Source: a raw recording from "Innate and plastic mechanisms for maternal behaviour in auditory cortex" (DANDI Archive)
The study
Mouse pups away from the nest emit ultrasonic distress calls, and virgin females can learn to retrieve them while co-housed with a mother and litter. The authors image calcium in excitatory or inhibitory neurons of female auditory cortex during pure tones, pup calls or tempo-morphed calls, before and after co-housing.

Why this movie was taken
It is one of many recordings collected to compare sound responses across animals, cell types, sounds and stages of experience. This C57BL/6 virgin had been co-housed and was imaged in vivo 24 h after first retrieving pups. Prototypical calls (with the most common interval between syllables) were played; sound times are not stored. One grey two-photon panel shows a calcium indicator (type not recorded) in inhibitory neurons; a cell brightens as calcium rises with firing. The clip is 58.11 s (228 frames, about 0.26 s apart), from raw frames 81-314 of 1220. Each frame is a 7-frame (1.8 s) running mean with slight spatial smoothing, so brief events are blurred in time. Fine flicker is photon noise. Contrast is fixed; motion and bleaching are uncorrected. Scale is not recorded; orientation may be rotated or mirrored.

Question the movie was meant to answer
Do inhibitory neurons change in brightness while prototypical pup calls are played, and if so which ones and when?

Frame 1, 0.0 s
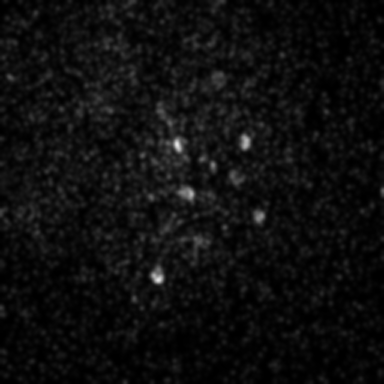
Inhibitory interneurons in the auditory cortex of a living virgin female carry a calcium indicator here, scattered sparsely among excitatory neurons that are unlabelled and so invisible. When an interneuron spikes, voltage-gated channels admit calcium, the indicator brightens, and the signal decays as calcium is pumped out and buffered. These cells release GABA onto pyramidal neurons and one another, shaping how strongly and how precisely cortex follows a train of syllables. In other work, maternal experience and co-housing alter cortical inhibition to pup calls; this female retrieved pups a day ago, so the recording asks which interneurons respond to calls at the prototypical rhythm.

At this moment five cell bodies stand out: an upper pair, one central, one to its right and one lowest. A fainter ring-like soma lies between the upper-right and right cells, probably because indicator is excluded from its nucleus, and another dim soma sits above the group. Faint strands below the central cell are probably dendrites or axons. Bright cells may be firing, or may simply hold more indicator, have higher resting calcium or lie nearer the focal plane. One frame gives only a starting level, and whether a call is playing is unknown.

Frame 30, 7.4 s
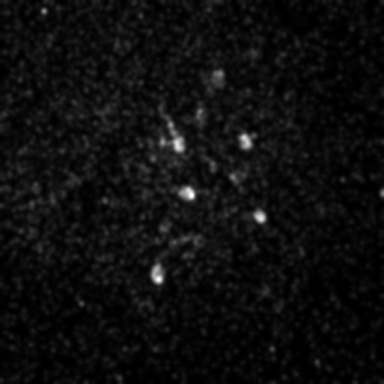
The interneurons change in two loose groups rather than all together. The upper-right and lowest cells are brightest near 1.5 s and then weaken, the upper-right one until about 6 s. The upper-left and right cells do the reverse: both fade until about 3.6 s, then climb together to about 7 s, the right cell nearly doubling and the upper-left one ending above its starting level. Calcium may be building in both during renewed spiking, call-driven or spontaneous, as it could in cells that share inputs.

Small shifts in focal depth could also explain much of this. The central soma goes from cap-shaped to compact as it brightens, and the dim uppermost soma becomes clearer over the same seconds, so the paired rise is only a candidate response. The upper-left cell's long process, probably a dendrite, was already clear at 1.5-3.1 s while its soma dimmed, and a sideways process joins it, as expected if the section slides along the cell. One faint strand leaves the top of the lowest soma, so it probably belongs to that cell.

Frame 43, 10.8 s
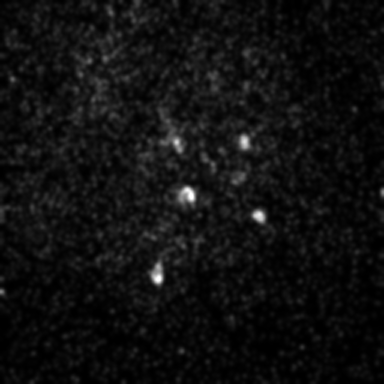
The imaging plane has probably slid back through the tissue, so most of this interval's change says more about which part of each interneuron is sampled than about its firing. The central soma dims and opens into a cap by 8.4 s, then brightens as a broader arc around a darker middle, as expected when the section cuts cytoplasm around an indicator-poor nucleus. The uppermost soma nearly vanishes, while the ring-like soma regains its rounded outline. The lowest soma narrows as its strand fades.

The upper-left interneuron dims in its soma and both processes, mostly by 9.2 s. Falling calcium after firing could do this, but its upper process partly reappears, more diffuse and slightly displaced, which favours movement.

The right cell stays bright for more than 3 s. That weakens the idea of a brief call-evoked transient, though sustained firing or high resting signal remains possible. No interneuron yet shows a clear call response.

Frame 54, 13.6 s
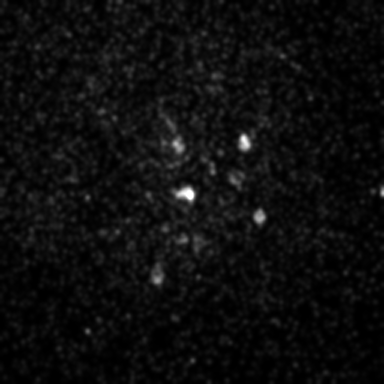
The interneurons again change in opposite directions, more like a shifting section through the tissue than one shared response to calls. The central soma closes from an arc into a compact body by about 12.3 s, then shows a taper on one side, probably the base of a dendrite. The upper-right soma brightens and elongates over the same period, while the right and lowest cells fade gradually. The lowest becomes a dim, hollow outline, as expected if the section now crosses its indicator-poor nucleus, although calcium clearance after firing could add to the dimming.

The upper-left cell's process sharpens near 12.3–12.5 s without matching brightening of its soma, which also favours a change of plane. The right cell's long bright phase has now ended, but it changes shape as it dims, so it remains a weak candidate. The upper-right and central rises could include real calcium entry; without sound times neither can be tied to calls.

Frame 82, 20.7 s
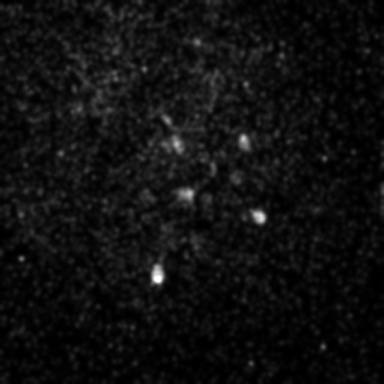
The lowest interneuron is now the strongest candidate for real calcium entry. After its dim, hollow low near 15.9 s, it brightens by 18.4 s, holds through 19.5 s, then reaches its brightest by 20.7 s. A single short burst should rise quickly and decay, so a climb this long would need sustained or repeated spiking. Yet its soma also fills in, and its strand, probably a dendrite, reappears at 18.4 s, so the section may simply be returning to indicator-rich cytoplasm.

The other interneurons do not follow it. The upper-right cell dims by 15.9 s and only partly recovers, while the central cell stays fairly bright until 19.5 s, then turns faint and diffuse as the right cell brightens and tilts. Faint round bodies, probably other somata, appear beside the central cell at the same time, which favours a late change of plane over opposing firing. No shared call response is evident.

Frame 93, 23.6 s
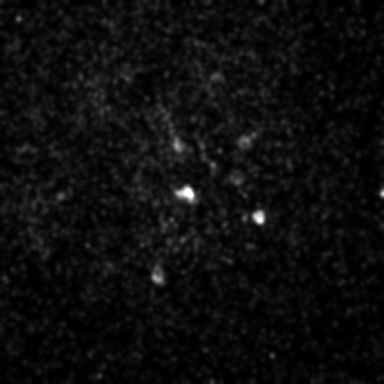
The central interneuron is now the strongest candidate for calcium entry: its soma brightens steadily from 21.2 s and is brightest by 23.0–23.6 s. The running mean stretches any abrupt rise to nearly 2 s, so renewed spiking could have begun faster than this ramp suggests. But the cell also regains the compact, tapered outline it had near 13.6 s, while the lowest soma again dims to a hollow body. That repeated pairing suggests the tissue has moved back toward the earlier plane, and it weakens the lowest cell's case, although calcium clearance could also produce its fall.

The upper-right soma fades into a ring around a darker middle, probably its nucleus, and the faint bodies beside the central cell disappear as the ring-like soma becomes clearer. The upper-right cell was bright near 13.6 s, so the plane is not identical or its calcium differs. The right cell stays bright throughout, with no call-like transient.

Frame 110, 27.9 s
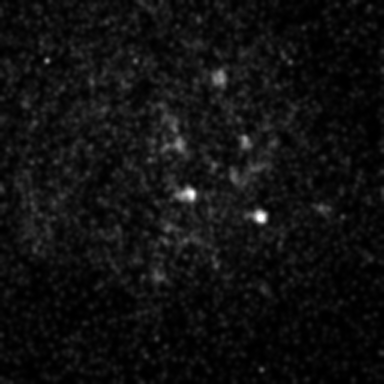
The right interneuron dips and recovers, the nearest thing to a transient in this interval. It dims by 25.1 s, then climbs to bright again by 27.1-27.9 s. Renewed spiking could reload it with calcium over about 2 s, but its soma also goes from round to tilted and gains a short side process, probably a dendrite base. Meanwhile the central soma opens into a cap and closes again, and the uppermost soma rises about fourfold, to its clearest so far. A shift in depth is the likelier cause. It is not simply a return to the section near 7.4 s, because the upper-left and lowest cells were bright then and are now at their faintest.

The upper-right soma fills in and is brightest at 26.4-27.1 s, then shrinks. The lowest almost disappears by 26.4 s, too completely for calcium clearance to be the simplest explanation. By 27.9 s the ring-like soma is a broken arc beside a faint strand, and a small soma beyond the right cell begins to show. The section is therefore probably moving into tissue it has not yet crossed.

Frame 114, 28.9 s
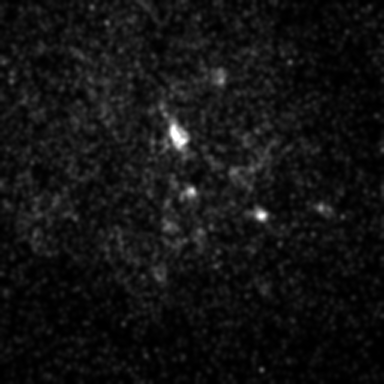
The upper-left interneuron flares, but two different things seem to be happening in it. Its soma brightens progressively from about 28.2 s, as calcium entry during renewed spiking could make it do. Its dendritic side then jumps between 28.7 and 28.9 s, giving an elongated profile that makes it the brightest cell in view. Each frame is a centred mean of seven, so a step confined to one frame means that a single raw image, near 29.7 s, was far brighter there than those before it. Calcium channels can load a soma within one frame, but so can a lurch of the tissue that brings bright cytoplasm into the plane.

The section is evidently moving. The central cell dims and shrinks, the upper-right one nearly disappears by 28.7 s, the right one weakens slightly, and the soma beyond the right cell becomes clear while the uppermost stays unusually bright. Selective firing is possible, but the upper-left rise comes during the largest refocusing so far. Whether a call triggered it cannot be told.

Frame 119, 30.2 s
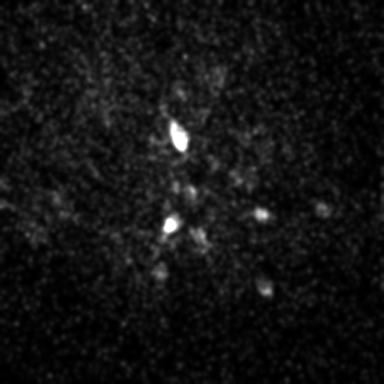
A second interneuron appears just below the central cell, and the likeliest reason is that the tissue has carried it into the plane. Its soma is dim at 28.9 s, clear by 29.4 s and intensely bright by 30.2 s. Over the same second two other structures, barely visible before, emerge with it: a process just beside it and a soma farther below the right cell. The ring-like soma and its strand dissolve, the central cell dims, and the upper-right one stays nearly lost. One calcium response would not hide some cells while revealing others.

In another recording from this mouse at the same stage, this cell is plainly visible throughout, so its darkness until now probably meant that the section was missing it. Spiking may still add calcium, because it outshines the structures emerging with it.

The upper-left soma fills out further and keeps its elongated profile, its process still attached. The two rises are less than a second apart, but with the plane moving and the running mean blurring time, their order need not be an order of firing. A link to calls remains untested.

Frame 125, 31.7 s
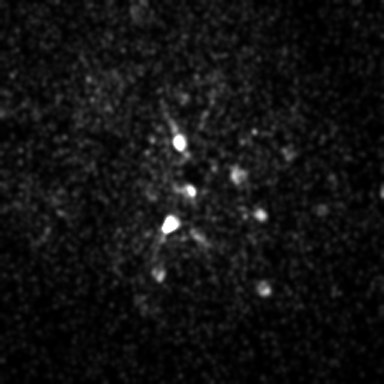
The elongated part of the upper-left interneuron's flare is too brief to be its calcium. It vanishes in one step between 30.5 and 30.7 s, exactly seven frames after it appeared, so it came from about one raw image of 0.26 s, with no decaying tail. Pumps and buffers would lower calcium over several frames and would not reshape the soma; a momentary lurch of the tissue is far likelier. A compact oval stays bright with its process sharpening, so raised calcium may remain there.

The cell below the central one stays intensely bright for more than 2 s, longer than the averaging window, so its signal is sustained. Repeated spiking would fit, but the soma farther below the right cell peaks with it near 31 s, as a lasting change of plane would produce. A strand, probably its dendrite, now runs from its taper past the side of the lowest soma. It takes a different path from the strand that left the top of that soma earlier.

The ring-like soma more than doubles, the central cell recovers, and a soma beyond the upper-right cell emerges, all together, while the soma beyond the right cell fades. That pattern suggests continued movement in depth.

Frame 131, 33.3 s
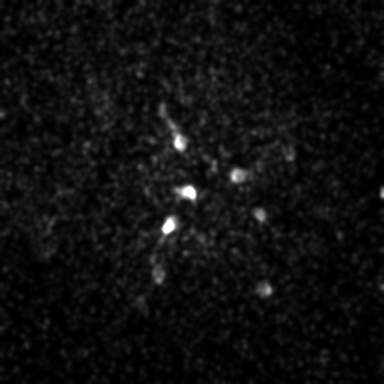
The two interneurons that flared are both losing signal gradually, as expected if spiking has slowed and calcium is being pumped out and buffered. The upper-left soma fades by about a quarter from 31.7 to 33.3 s, keeping its oval outline, so some of its signal probably was calcium. The cell below the central one fades by a similar fraction and stays very bright. Yet the soma farther below the right cell and the process beside the flaring cell fade too, so the section may be leaving all of them.

The ring-like interneuron is the new event: it peaks near 32.3 s at three to four times its usual brightness, then eases slightly. Spiking could load it with calcium. But the central interneuron climbs over the same seconds to its brightest of the recording so far, a soma beyond the upper-right cell emerges, and the right cell fades, which favours a change of depth. This is not the section seen near 13.6 s despite the similar central taper, because the upper-right cell, bright then, is now nearly absent. The upper-left dendrite also gains a bent distal stretch while its soma dims.

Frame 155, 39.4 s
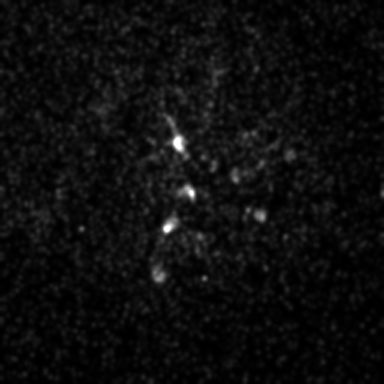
The interneuron just below the central cell loses signal unevenly, which fits calcium clearance less well than a moving section. Its soma holds until about 34.8 s, drops sharply by 36.4 s, then partly recovers by 38 s and stays there; clearance alone would fall smoothly. Its dendrite fades by about 34.3 s while the soma is still intense, and the signal later concentrates at one end, as if the plane now cuts the cell differently. Some raised calcium may persist.

The ring-like interneuron stays two to three times brighter than usual until about 38 s, its ring and a process clearly outlined, then falls back within a second or so. A soma beyond the upper-right cell peaks near 36.3 s and also fades, while the right cell nearly vanishes at 35.6 s and returns by 37.5 s. Prolonged firing of the ring-like cell is possible, but the opposite changes around it suggest refocusing.

The upper-left interneuron brightens again by 35.3 s, dips by 36.4-37.4 s and recovers by 38.4 s as a short second process appears opposite its dendrite. The central cell stays bright until about 37 s, then opens into a dimmer cap. No shared response is evident.

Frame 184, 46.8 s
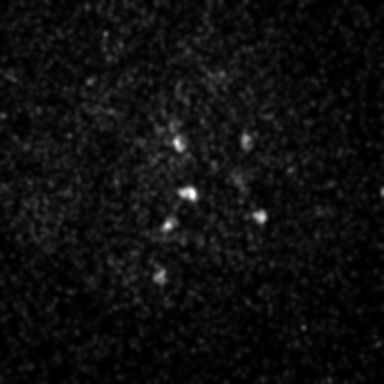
The interneuron just below the central cell holds its signal until about 42 s, loses more from 42.0 to 45.6 s, then levels off. This second fall comes over 12 s after it first appeared, late for simple calcium clearance, so the earlier plateau probably reflected a favourable depth, or continued firing. It still exceeds its dim state at 28.9 s, so the section has not fully left it and some calcium may remain raised.

Much of the late change looks like movement. The upper-left cell dims by 43.0 s while its dendrite is still long and clear; by 44.5 s its soma has brightened again and grown rounder just as the dendrite is nearly lost, and by 46 s it is dim once more. The upper-right soma reappears, the ring-like soma, rounded at 42.0-43.0 s, breaks up, and the lowest fades after brightening to about 42 s. The central soma regains its side taper and brightens. The upper-right cell reaches only about half its level near 13.6 s, so that section is only partly restored.

The right cell dims at 44.3-45.6 s and recovers by 46.8 s. Renewed firing is possible, but its side process also returns. No shared call response is evident.

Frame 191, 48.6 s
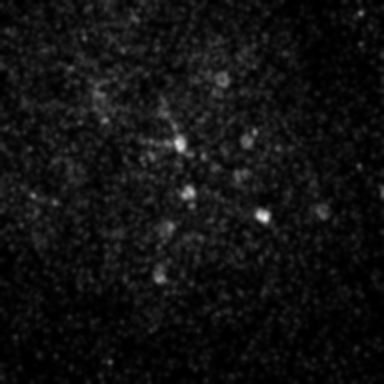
The tissue has probably shifted to another depth, so most of these interneurons are now being sampled through different parts. The uppermost soma emerges as a ring around a darker middle, probably its nucleus, by 48.1 s, and the soma beyond the right cell, seen before around 28-31 s, returns as a faint ring. Meanwhile the central soma shrinks from its bright tapered arc to a dimmer body, and the right one brightens and tilts. The same combination came just before the upper-left flare near 28.4 s. The running mean would spread even an abrupt shift over about 1.8 s.

The upper-left interneuron dims until 47.6 s, then recovers as two processes, probably dendrites, sharpen from its soma. Spiking can raise calcium in both soma and dendrites, but this cell also brightened when these neighbours last appeared, which favours refocusing and weakens the earlier flare as evidence of firing.

The cell below the central one becomes faint and diffuse by 48.6 s. Its outline broadens as it dims, so this late loss need not be calcium clearance. No shared call response is evident.

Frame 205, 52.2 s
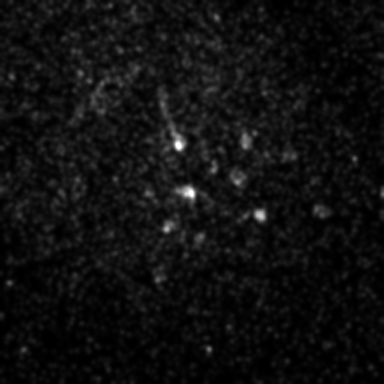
The imaging plane is probably still sliding, toward a depth that restores the central interneuron. Its soma is dimmest near 49.4 s, regains its side taper by 50.4 s, then brightens to about twice that low through 50.9-52.2 s. Renewed spiking could add calcium, but the taper returns before the soma brightens. The soma beyond the right cell does the opposite: it reaches its brightest near 49.9 s, as the central cell is at its faintest, and has lost about half that signal by 52.2 s. The uppermost ring vanishes by 49.9 s, the lowest soma nearly fades out, and the upper-right one is partly restored. The ring-like soma also rounds up, so this is not exactly any earlier section.

The upper-left interneuron keeps a bright soma while its sideways process disappears by 49.9 s and its upper dendrite lengthens into a straight strand by 51.7 s. Swapping one process for another suggests movement, not firing.

The cell below the central one condenses from a diffuse patch into a small bright body at nearly unchanged total signal, supporting defocus rather than calcium clearance as the cause of its loss at 48.6 s. The right cell dims modestly. No shared call response is evident.

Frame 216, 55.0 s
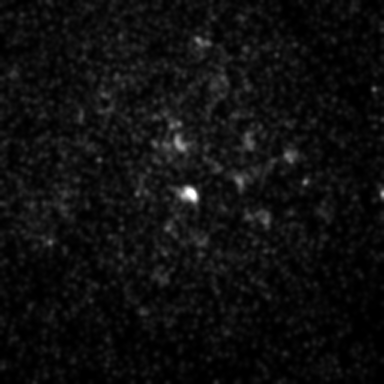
Most of these interneurons are probably leaving the imaging plane as the tissue slides to a depth little sampled before. The upper-left cell's dendrite becomes patchy by 53.2 s and is reduced to a stub by 54.0-54.5 s; its soma then dims into a crescent around a darker middle, probably its nucleus. Calcium clearance could lower the signal but would not carve that shape. The right cell fades to about a third, ending as a faint, spread outline, the ring-like soma loses its ring, and the cell below the central one nearly vanishes by 55.0 s.

A soma beyond the upper-right cell brightens to a peak at 54.0-54.3 s and then loses about a quarter of its signal. Spiking could contribute, but a faint process emerges between it and the ring-like soma by 55.0 s, and a new structure appears beyond the uppermost soma, favouring refocusing.

The central interneuron alone gets brighter, stepping up over two frames at 54.5-54.8 s as its soma fills out and its taper shortens. So abrupt a step means that one or two raw images were much brighter than the rest, by a burst of calcium entry or a lurch of the tissue. No shared call response is evident.

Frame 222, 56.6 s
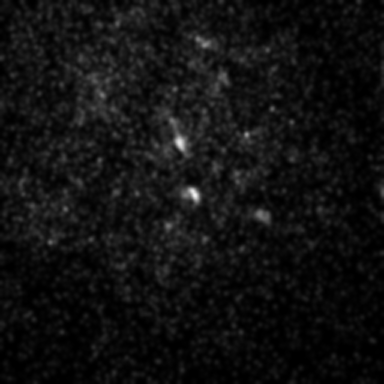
The imaging plane has probably slid back out of the depth reached at 55.0 s, bringing the upper-left and right interneurons into clearer section. The upper-left soma fills from a crescent into a spindle by about 55.8-56.1 s, then brightens to 56.6 s as its upper dendrite rejoins it as a continuous strand. Renewed spiking could add calcium to this late rise, but the shape recovers before the soma peaks, which favours refocusing. The right cell condenses from a faint, spread outline into a more compact body over the same period.

Other cells fade as these return. The soma beyond the upper-right cell is nearly lost by 56.1 s along with the process beside it, so its earlier brightening was probably a depth effect rather than firing. The central soma stays bright until about 56.1 s, then drops by some 40% within two frames and opens into an arc around a darker middle, probably its nucleus. The drop comes seven frames after its step up, so that bright phase came from only one or two raw images, near 55.3-55.6 s. Calcium clearance would leave a tail, so a brief displacement is likelier than sustained firing. No shared call response is evident.

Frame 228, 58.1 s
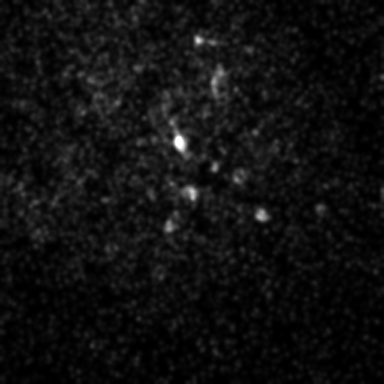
The upper-left interneuron now gives a late, weak candidate for calcium entry: its soma climbs from 56.6 s to near the display ceiling by 57.9-58.1 s, with its dendrite still attached. Renewed spiking would fit, but the dendrite does not brighten with the soma and its distal part grows vaguer, while the soma changes from a spindle to a fuller oval.

Refocusing probably contributes. The uppermost soma emerges as a hollow outline, the ring-like soma regains its ring, a faint soma returns beyond the right cell, and the right cell sharpens as the central one dims. This is the third time the upper-left cell has brightened as the uppermost soma and the one beyond the right cell emerged, after 28-30 s and 48-49 s. Repeated firing at just those depths would be a coincidence. The cell below the central one also reappears, while the upper-right soma fades out.

The clip ends before any decay could test the upper-left rise. Several interneurons changed brightness, most strongly around 29-33 s, but that was also when the tissue moved most. Depth shifts and missing sound times leave call responses unproven.

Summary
Inhibitory interneurons in auditory cortex release GABA onto pyramidal cells and one another, shaping how cortex follows sound. Spiking opens calcium channels, so the indicator brightens; pumps and buffers then lower calcium and the signal fades.

For the first 28 s, these sparse cells brightened and dimmed largely out of step. Rises in the right and upper-left cells (about 7 s), lowest cell (20.7 s) and central cell (23.6 s) came with altered soma outlines, so shifting depth probably explains much of them. Around 28 s the section moved into other tissue and never fully returned. The upper-right cell vanished for several seconds, while the cell just below the central one, a soma farther below the right cell and others emerged. The upper-left cell flared (28.7-30.5 s), but its elongated part came from about one raw image of 0.26 s, too brief for calcium; its soma stayed bright. The cell below the central one was intense at 30-33 s and faded unevenly to 48.6 s. The ring-like cell rose three- to fourfold at 32.3 s and fell back after 38 s. Later changes again looked mostly like refocusing, including a one- or two-image jump in the central cell near 55.5 s.

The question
The movie answers this only in part. Several inhibitory neurons change in brightness during the recording, but it cannot show that calls caused this, and much of the change is movement. The candidates that remain are the upper-left soma (about 29-33 s), the cell below the central one (30-33 s) and the ring-like cell (31-38 s). All are moderate to weak, because other structures appeared or vanished at the same times. No response shared by all cells is evident. Sound times, motion correction and repeated trials would be needed to separate call responses from spontaneous firing or depth shifts. One recording cannot show an effect of co-housing.

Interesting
1. The upper-left cell brightens three times (28-30, 48-49 and 57-58 s), each time as the uppermost soma and the one beyond the right cell emerge. A recurring depth explains this better than repeated firing, though arousal could drive both movement and spikes. I am fairly confident of the association. A calcium-insensitive marker in the same cells would separate the two.

2. The cell below the central one goes from inconspicuous to the brightest. In another recording from this mouse at the same stage it is visible throughout, so it was probably out of the plane at first, not silent. Its extra brightness at 30-33 s may still be calcium. In that recording the ring-like and upper-right cells each rise strongly and decay over seconds while most neighbours do not follow, which is closer to what firing should look like. Volumetric imaging with cell-attached recording would test this.

3. The tissue seems to move by a large fraction of a soma. Depth shifts of several microns are known in awake mice, but somata about 10 microns across usually change little with them (PMC7318612), so whole cells coming and going implies more. The cause, perhaps posture or arousal, is a guess. Body and pupil video with a reference volume could test it.

